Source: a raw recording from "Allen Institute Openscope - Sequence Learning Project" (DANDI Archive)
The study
Head-fixed mice on a running wheel passively watch three 2 s natural movie clips (A, B, C) while two-photon imaging records visual cortical areas before, during and after training on the fixed sequence A-B-C. It asks whether cortical neurons come to predict a learned sequence, and whether several areas do so.

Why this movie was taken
It is one of many recordings, not chosen for what it shows, so it may be uneventful. Training session, repeats 388-398 of 500, no earlier training on record; awake male mouse 695164, 139 days old, Cux2-CreERT2;Camk2a-tTA;Ai93(TITL-GCaMP6f), 39 min into the session. Primary visual cortex (V1), one plane 247 µm deep. GCaMP6f in upper-layer excitatory neurons brightens when a cell fires. Left: fluorescence, fixed contrast. Right: same field as dF/F against each pixel's median in this clip, 0% black to +75% white, more smoothed; flickering speckle is noise. Pixel 1.21 µm; 142 frames, 0 to 59.32 s, about 0.42 s apart, each averaging 4 raw frames, so fast timing is blurred. Clips run back to back: C from -1.2 s, A 0.8, B 2.8, C 4.8, A 6.8, then the same 6 s cycle to C at 58.9 s. Running speed 0 cm/s throughout. Motion-corrected by the authors; no bleaching correction stated.

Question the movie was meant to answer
Which cells change in brightness, when, and does their activity bear any relation to the clip being shown or its place in the sequence?

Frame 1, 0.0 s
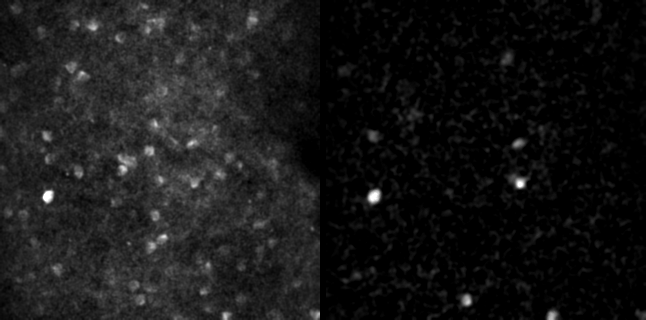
Excitatory pyramidal neurons of upper-layer V1 fill this plane, 247 µm down, probably layer 2/3. They receive visual drive from layer 4 and neighbouring pyramidal cells, local interneurons keep their firing sparse, and feedback from higher areas can carry context such as expectation. Each spike burst opens voltage-gated calcium channels, and calcium bound to GCaMP6f brightens the soma for some hundreds of milliseconds after firing. Many somata show as dim rings, because the indicator is largely kept out of the nucleus; the haze between them is probably dendrites, axons and out-of-focus cells. The dark patch at one edge probably lies under or within a blood vessel.

The experiment asks whether neurons merely respond to features in each clip or, after hundreds of A-B-C repeats, also anticipate what comes next. The mouse is stationary, so running is not adding its usual gain.

Now, about 1.2 s into clip C, only a handful of cells stand above their own medians, while most visible somata do not. The strongest is a cell filled with signal across its whole soma, suggesting high calcium; a central cell and two near the lower border are also clearly active. This sparseness is typical of layer 2/3, but one frame cannot tie any cell to C: that needs recurrence every 6 s.

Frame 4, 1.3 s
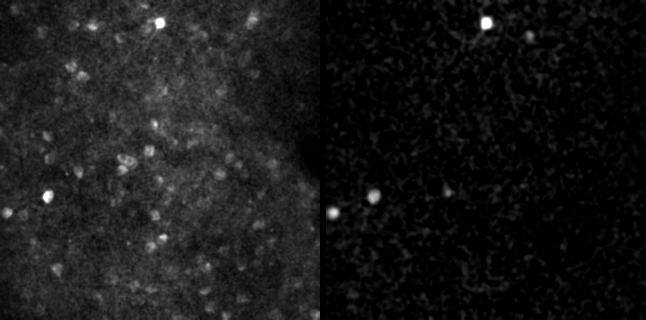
The active set of pyramidal cells turns over as clip C gives way to A at 0.8 s. The central cell and the two near the lower border fall back within one frame, about as fast as GCaMP6f clears after a brief burst, so their firing had probably stopped. A cell at the left edge begins rising about 0.4 s before the switch, peaks around it and is still bright. A cell near the top, quiet until then, jumps to the strongest signal in the field about 0.5 s into A, probably from a spike burst; a faint process beside it may be its dendrite.

The top cell could be answering a feature in A. The left-edge cell's earlier start fits the end of C, anticipation of A or spontaneous firing, but not a response to A itself; matching activity near 6.4 and 7.3 s would support a link to the sequence.

The filled cell's calcium falls by more than half as C ends, though it stays well above its median, and then recovers early in A. It therefore probably kept firing across the switch, in repeated bursts, and its filled look reflects high calcium more than a fixed feature of the cell.

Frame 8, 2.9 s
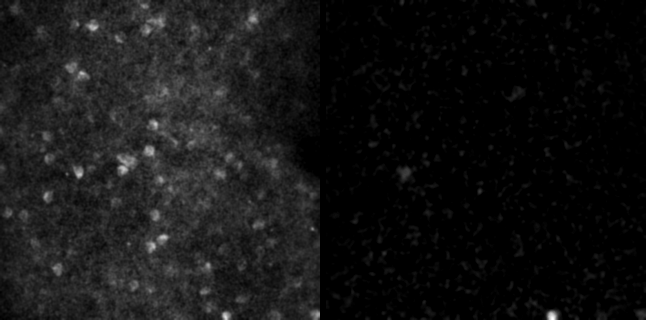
Clip A drives, or at least coincides with, a brief succession of small cell groups. The top cell's calcium clears almost completely within one frame, so it probably fired a single short burst early in A; the left-edge cell also fades. Two upper cells, one on each side, persist from that moment and strengthen about 1.3 s into A, joined by a cell at the left margin and one at the lower border. Most then decline together.

The lower-border cell is the exception: it dims, then flares again as A gives way to B, suggesting a second burst. Because this frame straddles the switch, that burst could belong to late A or B onset. A left-of-centre cell starts rising faintly before B, so B cannot have triggered it. Repeats near 8.1 and 8.9 s will test both.

The filled cell has now dimmed towards its neighbours, so its earlier fill was largely sustained firing rather than fixed heavy or nuclear indicator.

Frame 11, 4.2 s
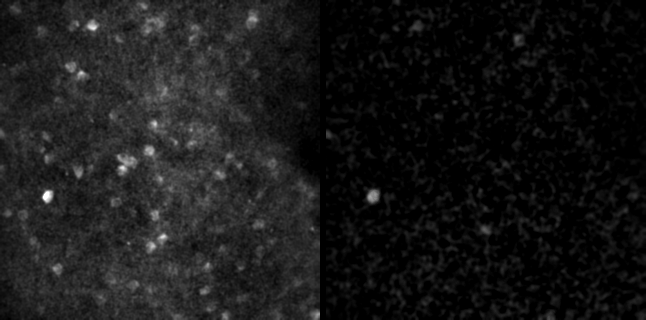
About 1 s into clip B, a new small group of pyramidal cells fires together. A left-hand cell, near its median half a second earlier, fills with calcium at 3.8 s and is still the strongest at 4.2 s, so it probably fired a larger or longer burst. A cell just below it, an upper-left cell and cells near the lower-right corner brighten in the same frame, the first two after a faint rise at 3.4 s, then largely clear. The delay favours a feature within B over its onset. The haze of dendrites and axons also brightens in this frame, so a brief shared network fluctuation could align them instead. A return near 9.8 s would separate the two.

The lower-border cell stays bright into B, is down to about half by 3.8 s and fades further by 4.2 s, so its burst spans the switch. The left-of-centre cell fades as B starts, giving no sign that B drives it.

The left-hand cell is the earlier filled cell, at the same place in a stable field. It has therefore fired during C, A and B, which weakens any claim of one preferred clip.

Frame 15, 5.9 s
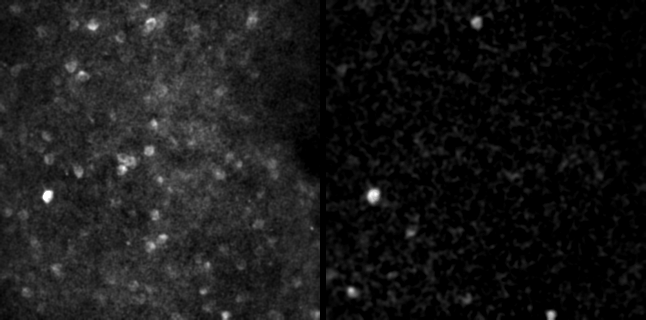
Clip C now completes its first 6 s cycle, and the filled left-hand cell is strongly active again: its calcium decays through late B, nears its median 0.2 s into C, then climbs to a peak at 5.9 s. It has fired at about the same point in C twice, as a C feature would predict. Its burst in mid-B still argues against exclusive tuning to C, and two passes could coincide by chance.

The central cell active at 0.0 s does not return, so that response was either unreliable, as is common in layer 2/3, or spontaneous.

Other cells fire in turn. The cell just below the filled one, which burst in mid-B and dimmed by 4.2 s, brightens again from 4.6 s to 5.0 s and fades by 5.5 s. Its second burst starts before C, so late B drive, anticipation of C or spontaneous firing all fit. The same lower-border cell that fired across the A-to-B switch flares about 0.7 s into C, so it has now been active in all three clips. As it weakens, a ring-shaped cell near the top and another near the lower-left corner brighten. Matching activity near 11.5 and 11.9 s would support a C response.

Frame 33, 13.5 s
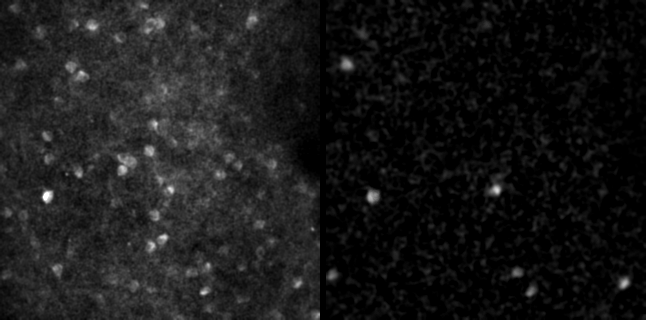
One cell now gives the best evidence so far for a clip-locked response. The cell near the top fires strongly 0.4 s into A, one cycle after its earlier burst, again with a faint dendrite-like process, and answers the next A weakly, about 0.2 s in at 13.0 s. That response has nearly cleared by 13.5 s. An early A feature or the C-to-A transition could drive it.

The left-edge cell meets its prediction too: it flares at 6.7 s, at the end of C and slightly before the top cell, lighting a fine process. It is equally bright at 10.9 s, around the B-to-C switch, and only faintly active at 12.6 s, so the link is not exclusive.

The filled cell stays near its median at 9.7 s in B, but it fires 0.6-1.0 s into C, its third C in a row, and again in A at 13.5 s. A C feature remains possible, yet it is plainly not tuned to C alone.

From mid-B a lower cell stays bright through all of C and into A, too long for one GCaMP6f transient, so it probably kept firing for over 3 s. A cell right of centre fires with it and lights several dendrites. The lower-right corner cell recurs at 10.1 s, 1.3 s into B. Late A is almost silent at 8.4 s.

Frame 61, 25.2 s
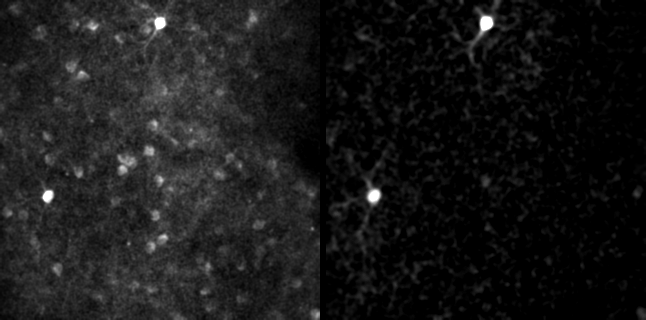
The cell near the top now behaves like a reliable clip-locked neuron. It is active at 18.9-19.4 s, in the first 0.6 s of A, and fires much harder 0.4 s into A at 25.2 s, so it has responded early in all five A presentations, weakly in the third. It is quiet at 24.4 s, late in C, which argues for a response to A rather than early anticipation. The fixed order cannot separate an A feature from the C-to-A transition. Its dendrites light up on both sides of the soma, probably because back-propagating spikes open calcium channels there.

Other cells mark the end of C. The left-edge cell is bright by 18.5 s, about 0.3 s before A, and again at the switch at 24.8 s. A lower cell has fired late in each of the five Cs so far, strongly at 12.6 and 24.4 s and faintly in others. Features late in C could drive both; anticipation of A cannot yet be excluded.

B has recurring cells too: the lower-right corner cell has fired 1.0-1.3 s into four Bs in a row, and the cell right of centre in three. Late A and B onset are again nearly silent at 20.6-21.0 s.

The filled cell, quiet until 21 s, brightens in mid-B, peaks in C at 23.6 s, dims, then lights its dendrites in A at 25.2 s, so its bursting is not tied to one clip.

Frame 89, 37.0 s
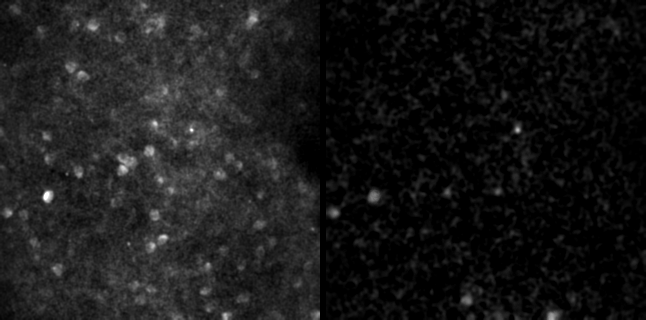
The cell near the top fires strongly again 0.2 s into A at 31.1 s, lighting a dendrite, so it has now been bright early in all six A presentations before this one. It has largely cleared by 32.0 s and is quiet late in C. It is still quiet at 37.0 s, but only 0.1 s into the next A, too early to call a failure. Weak activity about 1 s into B at 27.8 s shows that it is not exclusive to A.

The left-edge cell instead fires before A: it jumps at 30.7 s and again at 36.6 s, 0.2-0.3 s ahead of the switch, and is already fading once A starts. Late-C drive or anticipation of A could explain this; a response to A could not.

B recruits a sequence from 33.2 s: a central cell 0.4 s in, an upper-left cell at 1.3 s, then a left-of-centre cell that peaks at 34.5 s, about 0.4 s before C. That upper-left cell is not the one from the first B group, which fires here earlier and more weakly, and which also burst in mid-C at 29.9 s.

The filled cell fires hard 1 s into B at 27.8 s, through C and A from 29 to 32 s, then again in mid-B and mid-C. The lower-border cell is likewise active in all three clips, often half a second or so after onset, so neither prefers one clip.

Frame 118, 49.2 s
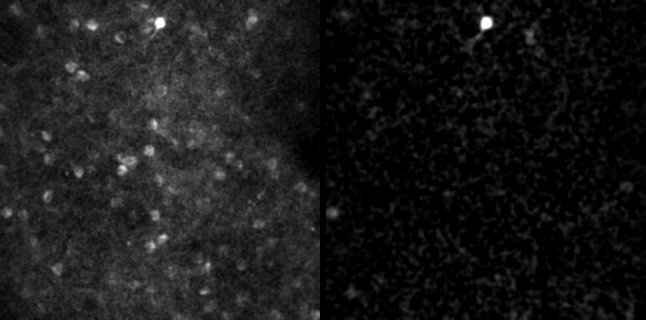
The cell near the top fails once and then recovers. It stays dark 0.5 s into A at 37.4 s, when earlier responses were bright, so this is a true miss. It answers modestly 0.4 s after onset at 43.3 s, then fires hard enough at 49.2 s, 0.3 s in, to light a dendrite: eight of nine A presentations. It shows no rise at 48.0 or 48.4 s, late in C, so it still looks driven by A or the switch. Its varying strength probably reflects trial-to-trial changes in spike number.

The left-edge cell again leads it, jumping at 48.8 s, just before A, after missing the previous switch at 42.9 s.

At 1.3 s into A, an upper-left cell bursts with an upper-right and a lower-border cell. This only partly repeats the first A group: the strong upper-left cell is a close neighbour of that group's cell, which rises faintly beside it, and the upper-right cell is a different one. Late in B, at 46.3 s, two cells that fired together late in an earlier B fire again and clear by C onset, as a B feature could explain.

The filled cell bursts mid-B at 40.0 s and early in A at 43.3 s, then stays near its median. The lower-border cell keeps firing in A, B and C. Early B is nearly silent.

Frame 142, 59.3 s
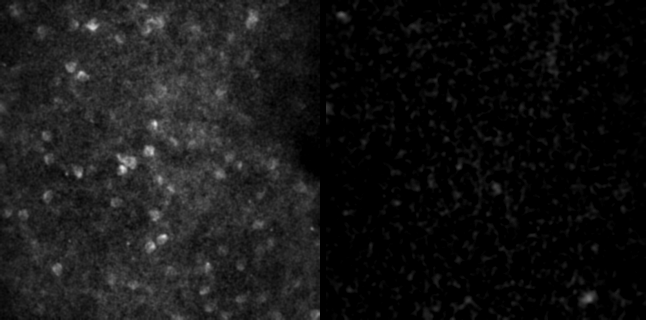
Small pyramidal groups again take turns, and several recurrences now stand out. The cell near the top is quiet just before A, then fires strongly 0.2 s in at 55.1 s and is fading by 0.6 s, making nine of ten A presentations. It also brightens less strongly in B at 57.6 s, so its preference for A is not absolute. The left-edge cell again leads it, bright at 54.7 s, about 0.2 s before the switch. A rise that starts before A fits late-C drive or anticipation.

The upper-left cell from late in the previous A bursts again 1.2-1.6 s into this A, at 50.1-50.5 s, and 1.5 s into the next, at 56.4 s: three As in a row, after none of the first seven.

The other upper-left cell fires hard 0.7-1.2 s into B and decays by 1.6 s. It has also burst in mid-C, so it is not a pure B cell. The haze brightens with it, suggesting a shared network rise. An upper-right cell lights a process, probably a dendrite, late in both Bs, at 52.2-52.6 s and 58.5 s, and clears by 0.4 s into C.

The filled cell gives a single burst, in mid-B at 51.7 s. The lower-border cell fires in B, C and A. Overall, a few cells look clip-locked amid variable firing; without reordered or omitted clips, none demonstrates prediction.

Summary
In this patch of upper-layer V1, visual drive recruits a few excitatory neurons at a time, while most labelled cells stay near their own baseline. Spikes let calcium in, GCaMP6f brightens the soma, and many transients clear within a frame or two, so active groups turned over within each clip.

The most repeatable neuron, near the top, fired in the first 0.6 s of A in nine of ten presentations, with varying strength. A left-edge cell fired at the end of C or at the switch into A in eight of ten cycles, and faintly in one more. Others recurred for part of the movie: a lower cell late in the first five Cs, a lower-right corner cell 1.0-1.3 s into the first four Bs, and an upper-left cell late in the last three As.

The left-hand filled cell burst from 0 to 8 s and 11 to 15 s, was nearly silent from 15 to 21 s, fired densely from 21.5 to 32.5 s and intermittently to about 44 s, then burst once more near 51.7 s. It fired in all three clips.

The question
The movie answers it partly. The cells that change are sparse and mostly brief, and some follow the clips. The top cell recurs early in A, weakly at 13.0 s, and truly fails once, at 37.0-37.4 s. Its quiet late in C gives no sign of anticipation, but fixed order cannot separate A's features from its place after C.

The left-edge cell does rise before A, typically by 0.1-0.4 s, so it is the one candidate for anticipation. A late-C feature explains it equally well here. In a random-order recording of the same field five days later, this cell fired 1.6-2.0 s into several Cs whether A, B, C or grey came next, which favours the late-C feature. That session came after more training, with the mouse mostly running, so it is not a perfect control. Activity that ramps toward the next sequence has also been seen in mouse V1 before any training (PMC10849505), so a pre-onset rise alone does not show learning.

The filled cell and a lower-border cell are indifferent to clip identity but not to clip timing: both tended to fire about 0.5-1.5 s after onset of any clip and less around the switches.

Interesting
First, the whole field follows the sequence. The haze of dendrites, axons and out-of-focus cells dimmed late in A and at B onset in nearly every cycle, then brightened 0.5-1.5 s into B. Position in the cycle explained about 40% of its variation, against 8% for shuffled cycles. The change scaled with tissue brightness and was weak in the dark vessel, so stray screen light is unlikely. Confidence is high for the pattern; whether clip content or sequence position sets it needs reordered clips.

Second, the filled cell alternates between bursting and quiet periods longer than a full cycle. As the mouse never ran, arousal without movement, local network state or altered excitability could be responsible. Interictal-like events occurred in one of seven recorded mice of this genotype (PMC5604087), but those cover large cortical areas, unlike one cell's bursting. I am confident of the pattern, not its cause; pupil size and neighbouring activity would help.

Third, the filled cell and two lower-border cells are active together in all three clips, including 0.0, 5.9, 27.3, 29.4, 35.8 and 37.0 s. The second border cell correlates with each of the others more than time-shifted traces do, but the filled and first border cells do not clearly correlate directly. A loose ensemble with shared input is possible; confidence is moderate, and session-long correlations would test it. Strong bursts of the top and filled cells also light their dendrites, probably through back-propagating spikes.

